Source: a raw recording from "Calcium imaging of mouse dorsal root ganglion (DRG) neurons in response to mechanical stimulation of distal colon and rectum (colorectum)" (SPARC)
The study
The authors removed mouse colorectum with its spinal nerves and DRGs still attached, kept them in warm Krebs solution, and stimulated the colorectum by distension, mucosal shear and chemicals, to characterize colorectal sensory neurons and locate them across ganglia.

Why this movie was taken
It is one of many recordings, across ganglia and stimuli, and was not chosen for what it shows. It films the L6 DRG of a male mouse, 25.8 weeks, zymosan group. VGLUT2 sensory neurons express GCaMP6f (brighter when calcium rises). The stimulus, read from the file name, is probably graded distension (15 to 60 mmHg); onset times are not recorded. Only a small share of a ganglion's neurons serve the colon. Top: widefield fluorescence, reduced in size. Bottom: same field, aligned, each spot's rise over baseline relative to its surroundings (black none, white 4%), lightly smoothed; field-wide changes are hidden, and movement, focus shifts or debris can light it up. 175 frames, 0 to 34.8 s, one kept in 12, so brief events can be missed. Scale not recorded.

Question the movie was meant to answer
Do any neurons in this ganglion change their calcium signal during the colorectal stimulus, and if so which and when?

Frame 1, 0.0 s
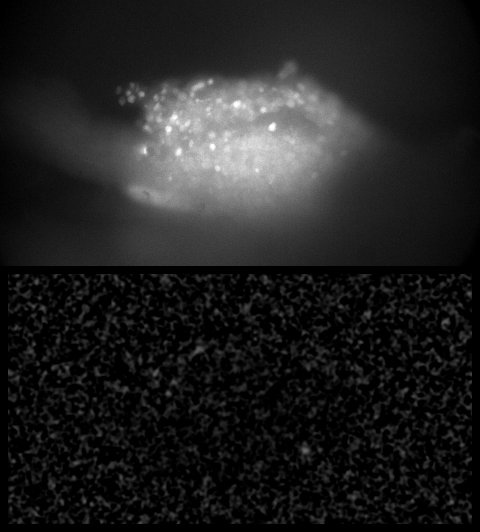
The L6 dorsal root ganglion holds the cell bodies of sensory neurons, each with one axon that splits toward the periphery and the spinal cord. In colorectal afferents, stretch of the gut wall opens mechanically gated channels in the endings, and the resulting spikes travel toward the cord. When spikes invade the soma, voltage-gated calcium channels open and GCaMP6f brightens, then fades over a second or so as calcium is cleared. Graded distension, if that is the stimulus, would recruit low-threshold afferents first and high-threshold ones at noxious pressures; zymosan, in other work, can sensitize these afferents.

At this moment the ganglion appears to be near rest. Many VGLUT2 somata stand out, densest along one margin and near the end joining the thicker nerve trunk, while deeper cells blur into a haze. Their steady brightness probably reflects differences in GCaMP expression, resting calcium or cell health, so it does not identify colonic neurons. The rise map is mostly noise. One faint, compact spot on the opposite flank could be a soma slightly above baseline, and a weaker streak lies by bright cells at the crowded margin, where slight tissue movement could produce it. Neither can yet be called a response.

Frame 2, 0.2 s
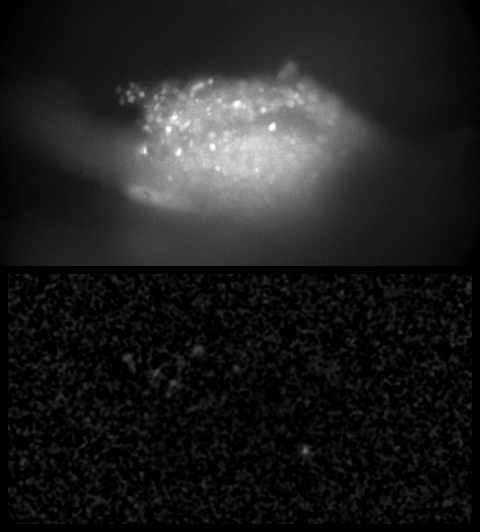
The ganglion still looks close to rest, but the compact spot on the flank opposite the crowded margin holds its place and stands out a little more clearly, so random noise is now an unlikely explanation. It could be a single deep soma with calcium slightly above baseline, from ongoing firing or slow clearance after earlier spikes. Because it was already raised when the movie began, its onset is unknown and it cannot be tied to the colorectal stimulus. A cell that slowly dims or drifts out of focus later would also look raised here.

Several weak patches now appear together around the bright somata of the crowded margin, including the small cluster at its outer edge. Near-simultaneous, faint changes beside bright cells fit a slight tissue shift better than several afferents being recruited at once. If they are calcium signals, they should grow and settle on individual somata.

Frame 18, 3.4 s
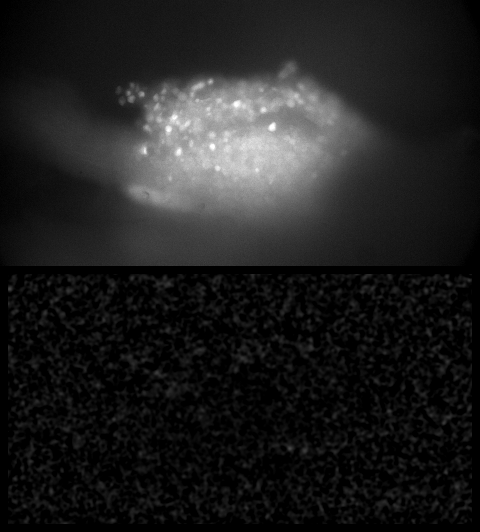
The neuron-sized spot on the flank opposite the crowded margin loses its excess calcium signal over about a second, from about 1.5% to near the noise by 1.2 to 1.8 s. This would suit a soma clearing calcium after spikes that preceded the movie, and it argues against the slow dimming considered earlier. A second spot immediately beside it emerges by 1.4 s, while the first is still falling. The first brightens again at 2.4 to 3.0 s, so that both stand near 1% together, and both are still faintly visible at 3.4 s. Two adjacent neurons may each have fired a few spikes. Their different onsets weaken a single tissue shift as the cause, but changes this small remain open to local movement or focus.

The patches among the crowded somata flicker and weaken without settling on individual cells, which favours movement or focus over afferent recruitment. No neuron has shown a strong or sustained rise, so nothing yet marks a response to the colorectal stimulus.

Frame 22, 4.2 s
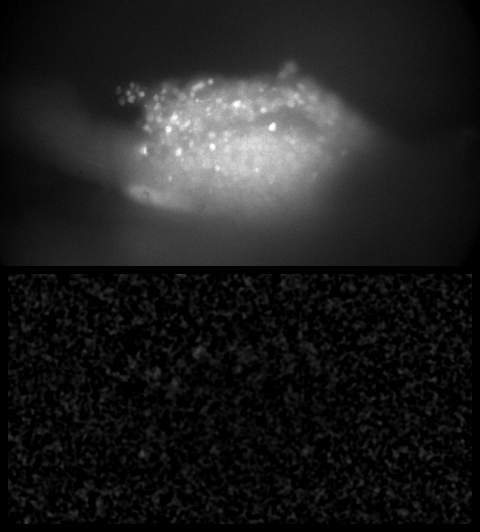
The ganglion still shows no clear afferent response, and the weak pair on the flank opposite the crowded margin has sunk close to the noise by about 3.8 s. That ends a small, brief change that the two cells never repeated strongly enough to separate firing from local movement.

The most visible change now lies at the crowded margin, where one patch beside the elongated group of bright somata brightens by 3.8 s and holds its place, slightly broader, through 4.2 s. A slow, small climb could be a neuron firing at a low rate, with calcium entering a little faster than it is cleared. However, this patch was already lit at the start of the movie, a little more strongly than now, so it is wavering rather than newly active. Patches near other bright cells toward the thick nerve trunk strengthen over the same interval, and a slight focus or tissue shift would brighten several bright somata together, so that remains the likelier cause. A compact spot near the trunk end of the opposite flank appears at 4.2 s at about 0.9%, and cannot yet be counted as activity.

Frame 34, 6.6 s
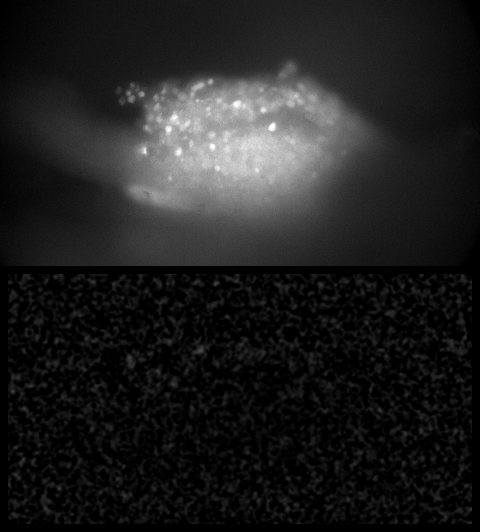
The ganglion's neurons remain without a clear response, and the slow climb considered for a cell beside the elongated bright group did not continue. Its patch is nearly lost at 4.6 s, returns at 5.0 s, is lost again around 5.4 to 5.8 s, and is weakly back by 6.2 to 6.6 s, never clearly stronger than before. Steady low-rate firing should let calcium build up or hold level in the soma, so this weakens that reading. Separate small bursts are still possible, but other patches among the crowded somata near the nerve trunk also come and go at similar strength, as slight tissue movement would produce.

The compact spot near the trunk end of the opposite flank stays in place at 4.6 s, is faint at 5.0 s and is gone by 5.4 s. That decay would suit one soma clearing a little calcium, but a single change this small could also be a focus shift. If distension has begun, it has not visibly recruited afferents here.

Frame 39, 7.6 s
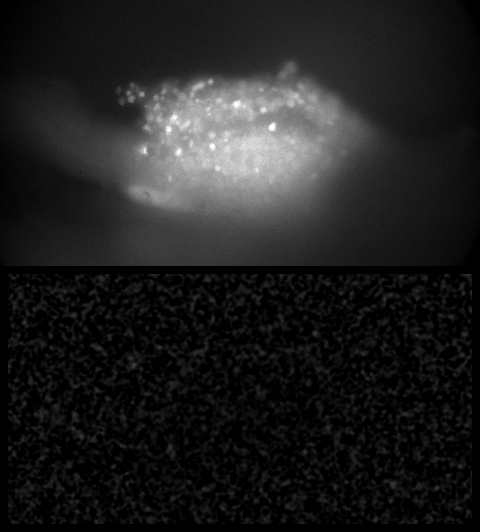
The ganglion's neurons still show no clear response, and the small changes near the nerve trunk look even less like afferent firing. At 6.8 s three patches stand out together among the crowded somata there, but the two deeper ones weaken at 7.0 s and are essentially lost by 7.2 s. A soma that had filled with calcium would usually take longer to clear it, so a brief tissue or focus shift explains this shared flicker better than three neurons firing together, although signals this near the noise cannot time a decay precisely.

The third patch, nearest the trunk, lasts longer, staying in place through 7.4 s and fading by 7.6 s without ever growing. One neuron firing a few spikes could do this, but so could slight drift beside bright cells. The patch by the elongated group returns at 7.2 s and is nearly lost again by 7.6 s, continuing its earlier flicker. Any distension so far has recruited no afferent detectable here.

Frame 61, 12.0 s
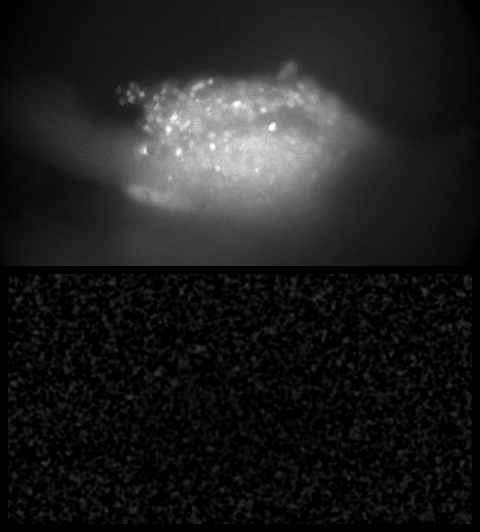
One neuron just inward of the elongated bright group probably fires a spike or a short burst, giving the brightest change so far. Its soma-sized spot is absent at 9.8 s, rises abruptly to about 3% above baseline at 10.4 s, is still clear at 10.6 s and is lost by 11.2 s. The steep rise and smooth fall, halving in about a quarter of a second, suit calcium entering with spikes and then being pumped and buffered away. In other L6 recordings with this indicator, a single spike usually raised somatic fluorescence by more than 3%, and it returned to baseline within 1 to 2 s (PMC6513768). A single flash could still be a passing bright particle.

The weaker patch seen by the same bright group at 11.2 and 12.0 s lies at a different place. It was already faintly lit while the neuron flashed, so the signal did not move from one place to the other. That patch and another closer to the nerve trunk keep wavering without growing, which fits small focus or tissue shifts. Any distension so far has produced no sustained afferent recruitment.

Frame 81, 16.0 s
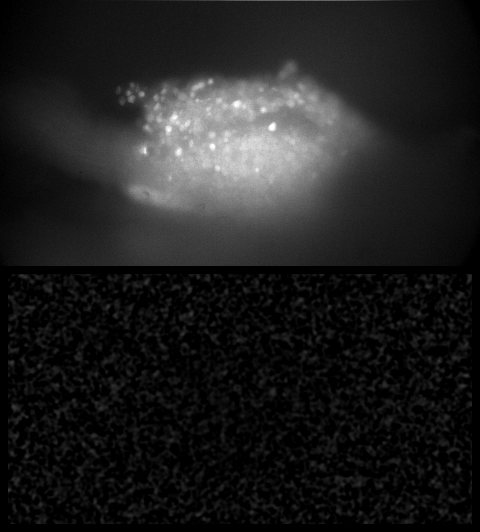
The neuron just inward of the elongated bright group probably fires briefly again, about four seconds after its first flash. The spot stands out at 14.6 to 14.8 s in the same place as at 10.4 s, about 2% above baseline, is absent at 14.0 s and is back in the noise by 15.4 s. Recurrence at one place, with a similar quick rise and sub-second fade, favours one fixed soma firing one or a few spikes over a tissue shift. Otherwise the crowded margin grows quieter: the patches present at 12.0 s are lost by 12.6 s, so neither soma was building up calcium as sustained firing would make it do.

The brightest isolated soma in the middle of the ganglion shows a faint rise relative to its surroundings, emerging gradually from about 13 to 14 s and still small at 16.0 s. It could be the start of a slow calcium increase, but the tissue around it has been dimming steadily, so slow focus drift or uneven bleaching could produce it too. No group of afferents is recruited.

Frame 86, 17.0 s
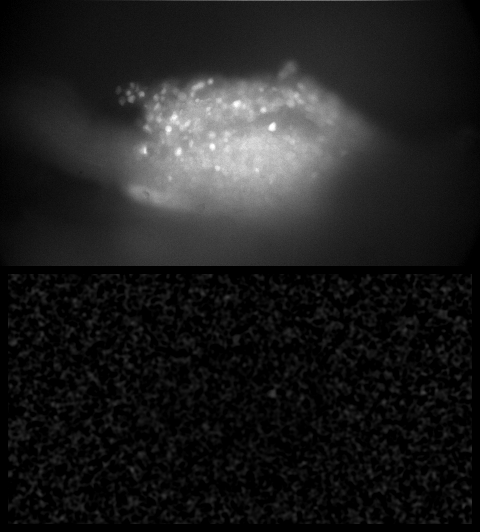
The ganglion's neurons show no new burst, while the brightest isolated soma in the middle of the ganglion keeps a small rise relative to its surroundings. Its spot stays on the cell through this second at about 0.8%, far below the map's 4% ceiling. Low-rate firing, with calcium entering slightly faster than the soma clears it, would produce such a slow climb. Slow focus drift, or surroundings that dim faster than so intense a cell, would produce it equally well, and nothing yet links the rise to colorectal distension.

A second small patch emerges on the opposite flank at its trunk end by 16.4 s, is strongest at 16.6 to 16.8 s at about 0.9% and is fading at 17.0 s. It lies where the compact spot at 4.2 to 5.0 s appeared, so it may be one soma firing a few spikes from time to time. It lies beside a small dark mark on the ganglion's bright edge, so slight movement could also make it flicker. No group of afferents is being recruited.

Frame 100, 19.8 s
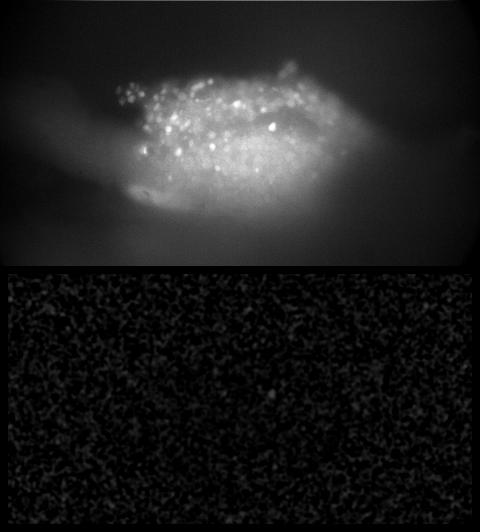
The brightest isolated soma in the middle of the ganglion keeps its small rise throughout this interval, while the rest of the ganglion stays nearly quiet. Its spot is present at every moment from 17.0 to 19.8 s, at roughly 0.7 to 1.2%. If it is calcium, entry must be continuing, because GCaMP6f would not glow this long after one short burst.

The cell clump protruding from the margin, and a faint spot among the crowded somata toward the trunk, creep up over the same seconds, while several other bright somata fade. Separate cells drifting in parallel fit slow focus drift or uneven bleaching better than several neurons slowly gaining calcium together, and a brisk distension response would usually rise faster. The patch at the trunk end of the opposite flank returns very faintly at 18.4 to 18.6 s, barely above the noise. No group of afferents is being recruited.

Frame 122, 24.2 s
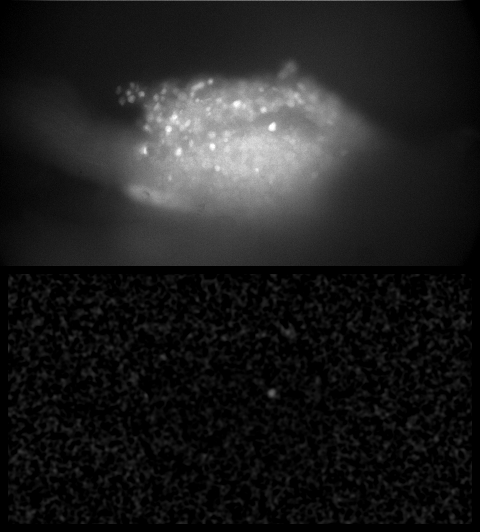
The neuron just inward of the elongated bright group gives its strongest calcium rise so far, probably a brief burst of spikes. It is absent at 22.8 s, appears by 23.2 s, nears the map's 4% ceiling at 23.4 s (about 8% in the unsmoothed fluorescence) and is gone by 24.2 s. Its place matches the 10.4 and 14.6 s flashes, so one cell is probably firing intermittently. The signal halves in about a quarter of a second, much as after the earlier flashes, which suits a soma clearing a small calcium load and is less natural for a drifting particle. Nearby somata do not flash with it, which argues against general tissue movement.

Weaker changes come and go elsewhere. The spot on the flank opposite the crowded margin, seen at the start, returns at about 21 s. The trunk-end patch on that flank wavers at up to 1% around 22.4 to 23.2 s. Each could be a few spikes, but both are small. The brightest isolated soma continues its slow, steady climb, to about 1.5% by 24.2 s, and a faint spot nearer the trunk persists. Coordinated afferent recruitment by distension is not evident.

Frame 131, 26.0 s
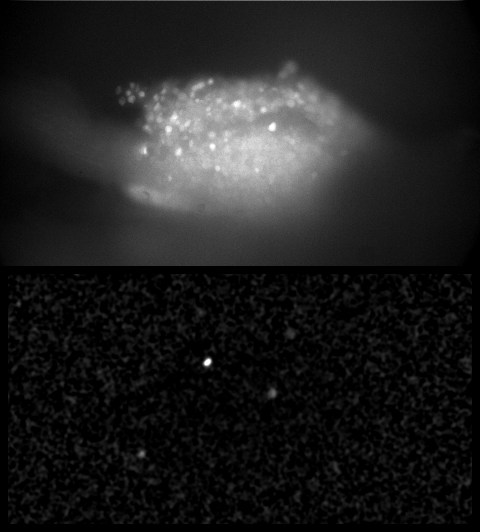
One neuron just inward of the elongated bright group now begins its largest calcium rise so far. It is absent at 25.6 s, and at 26.0 s it fills the map's 4% range and stands about 10% above baseline in the unsmoothed fluorescence. The spot lies exactly where the 10.4, 14.6 and 23.4 s flashes appeared, so a fixed cell firing intermittent bursts is likely, with spikes opening calcium channels faster than the soma can clear the calcium.

The patch at the trunk end of the opposite flank gives its own strongest rise just before. It builds from about 24.4 s, peaks near 2.3% at 25.4 s and is weakening at 26.0 s. It is compact, sits where the earlier faint flickers did, and brightens with no matching darker side, as a soma firing a few spikes would. That makes it a possible second active neuron, although a small particle or movement beside the dark mark is not excluded. The brightest isolated soma keeps its slow rise. The two brief changes do not start together, so a shared drive from distension is not evident.

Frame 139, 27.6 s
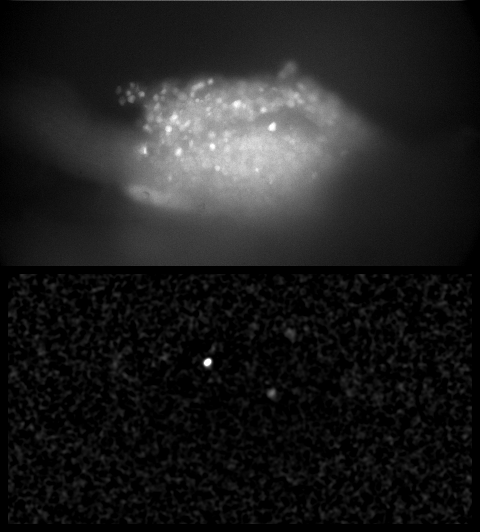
One neuron just inward of the elongated bright group is now very probably firing repeatedly, making it the movie's strongest candidate for an active sensory cell. Its calcium signal stays raised in one soma-sized place throughout, but in two waves. In the unsmoothed fluorescence it peaks about 16% above baseline at 26.2 s, falls to about 3% at 26.8 s and returns to about 14% from 27.2 to 27.6 s. Spikes slowing and then resuming would let the soma clear most of its calcium before more entered. In other L6 recordings single spikes usually gave more than 3% (PMC6513768), so each wave probably reports several spikes. A fixed position makes the passing particle considered earlier much less likely.

A faint rise beside it toward the margin, from 26.8 s, is too weak to call a second neuron. The trunk-end patch on the opposite flank is lost by 26.6 s, while the brightest isolated soma keeps its small rise. A weak patch on the cell clump protruding from the margin is probably slow drift. If distension is driving this neuron, it is recruiting one afferent rather than a group, but without an onset time that link is a guess.

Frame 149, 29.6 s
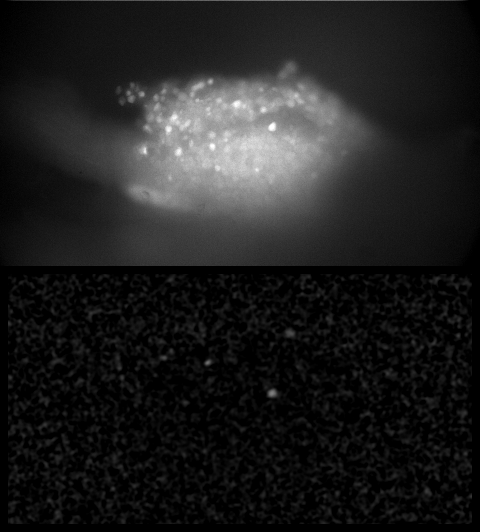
The neuron just inward of the elongated bright group clears most of its calcium and then probably fires again. Its signal falls smoothly after 27.6 s, halving about every 0.35 s, and is nearly back to baseline by 28.8 s. This is the gradual fade expected as pumps and buffers clear calcium from a soma, and it strengthens the case for real spiking. A second rise at the same place at 29.0 to 29.2 s, about 8% above baseline or half the size of the preceding waves, suggests a shorter burst. It is mostly cleared by 29.6 s with a similar half-time, so the two decays look alike and both suit GCaMP6f.

The brightest isolated soma keeps its slow climb, slightly stronger by 29.6 s, and does not follow these bursts. The faint spot closer to the trunk is present both when this neuron is bright and when it is dim, so the two are not trading signal through movement. The patch on the protruding clump persists without growing, so it is probably slow drift. One intermittently firing cell still does not show group recruitment by distension.

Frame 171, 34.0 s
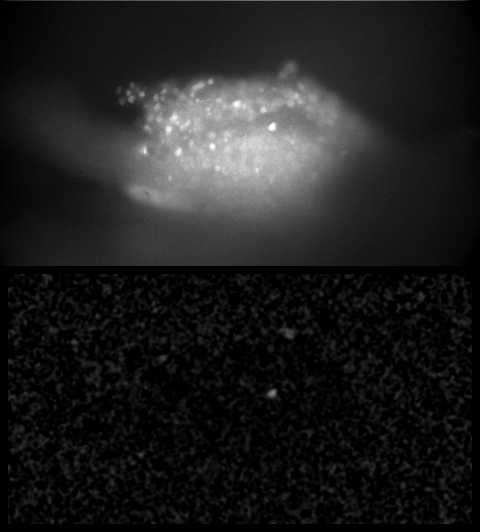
The neuron just inward of the elongated bright group probably fires two more bursts and then falls silent. Its calcium signal climbs from weak at 29.8 s to a peak at 30.4 to 30.6 s, partly clears by 31.0 s, rises again to a similar peak at 31.2 to 31.4 s, and then fades smoothly into the noise by about 32.4 s. Each peak is about 6 to 7% above baseline, less than half of the 26 to 28 s waves, so fewer spikes probably drove them. The last fade halves in about 0.4 s, as expected when spikes stop and the soma pumps and buffers its calcium away. The cell stays quiet through 34.0 s.

The trunk-end patch on the opposite flank returns weakly at 33.8 to 34.0 s, after this neuron has stopped, so the two are not driven in step. The faint spot closer to the trunk persists almost unchanged through these bursts and is too weak to call an active neuron. The brightest isolated soma keeps its small rise and the protruding clump its weak patch, neither following the bursts. Intermittent firing in one cell could be spontaneous or evoked by distension; no group of afferents joins it.

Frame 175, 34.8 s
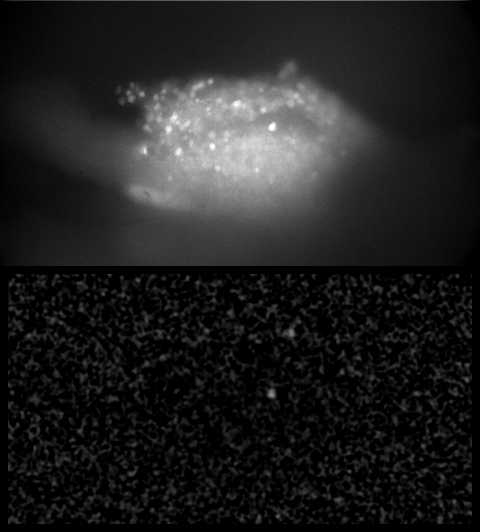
The ganglion ends the recording quiet, with no burst in the neuron just inward of the elongated bright group, which has stayed silent since about 32.4 s. If its earlier calcium rises were spikes, firing has stopped or become too sparse to detect. The trunk-end patch on the opposite flank is gone again by 34.4 s. The faint spot nearer the trunk is hard to see at 34.8 s only because the map's noise is stronger then; its level has hardly changed, so it gives no evidence of calcium clearance.

The brightest isolated soma still holds its small rise of nearly 2%, after climbing steadily from about 14 s until about 33 s. The protruding clump and the trunk-side spot climbed over the same period, and a parallel drift of separate cells fits slow focus change or uneven bleaching better than three neurons gaining calcium together.

Across the movie, one neuron very probably fired intermittently, from 10.4 to about 31.4 s and most convincingly from 26 s on, and the trunk-end site may be a second, weaker one. Without stimulus times that firing cannot be assigned to distension, and no group of afferents was visibly recruited.

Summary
The L6 ganglion holds sensory somata whose axons carry signals from periphery to spinal cord. When spikes invade a soma, calcium enters through voltage-gated channels and GCaMP6f brightens, then fades as calcium is cleared.

For the first 10 s the ganglion stayed near rest, with weak flickers, many beside bright somata and best explained by slight focus or tissue shifts. One soma-sized site just inward of the elongated bright group then became active. It flashed about 3% above baseline at 10.4 s, 2% at 14.6 s and 8% at 23.4 s, rose in two waves of about 16 and 14% at 26.2 and 27.6 s, and gave smaller bursts of 6 to 8% at 29.0, 30.6 and 31.2 s. It was silent from about 32.4 s. Its rises were abrupt and each fade halved in about 0.2 to 0.4 s, so this is very probably one neuron firing intermittent bursts. A second compact site, at the trunk end of the opposite flank, flickered several times and was strongest at 25.4 s (2.3% on the map). It may be another neuron. The brightest isolated soma rose slowly to about 2% relative to its surroundings, in parallel with at least two other sites, probably through focus drift or uneven bleaching.

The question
The movie answers it partly. One neuron very probably changed its calcium signal, at 10.4, 14.6 and 23.4 s and from 26 to 32 s; the 26.0 s frame shows it well, against its absence at 0.0, 6.6, 17.0 and 34.8 s. The fixed position, repeated bursts and smooth decays favour spiking over a passing particle or movement. The trunk-end site is a weaker candidate, and the brightest isolated soma is weaker still. No group of afferents responded together.

Whether distension drove the cell cannot be decided, because stimulus onset is unknown. In two other distension films of this ganglion the tissue image jumps in steps of about 5 s and several neurons switch on. Such 5 s steps match the lab's published protocol (PMC6513768). This film shows no such series, only a shared dimming of under 1% near 32 s, so it carries no visible mark of when pressure changed. Sparse sampling means brief responses could have been missed.

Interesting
1. The active neuron's bursts grew from single flashes to a peak at 26 to 28 s, then shrank before it fell silent. Rising gut pressure, spontaneous firing or zymosan sensitization could each do this. In one of the other distension films, a soma at the same place fired strongly (about 16%) at the first tissue jump, weakly at the second and not afterwards. In a shear film at this focal plane it flashed several times. It may therefore be a gut afferent, perhaps one sensing both stretch and shear, or a cell that also fires spontaneously. I am confident of the bursts, not of their cause. Every frame aligned to a pressure trace, with repeated and sham distensions and vehicle-treated mice, would separate these.

2. This neuron does not coincide with one of the most conspicuous somata at rest. Resting brightness may therefore report expression, depth or calcium load rather than activity, and some very bright cells could be damaged. This is a guess from one cell. Nerve stimulation or high potassium, plus a viability dye, would show which somata can still respond.

3. The first two flashes were about the size expected of single spikes in this preparation, where other work found usually more than 3% per spike, with recovery in 1 to 2 s (PMC6513768). If so, this film may resolve a colorectal-type afferent firing very sparsely before it bursts. Confidence is moderate, because only one frame in 12 was kept and the true peaks may be higher. The full-rate recording, or an electrode on the same soma, would test it.

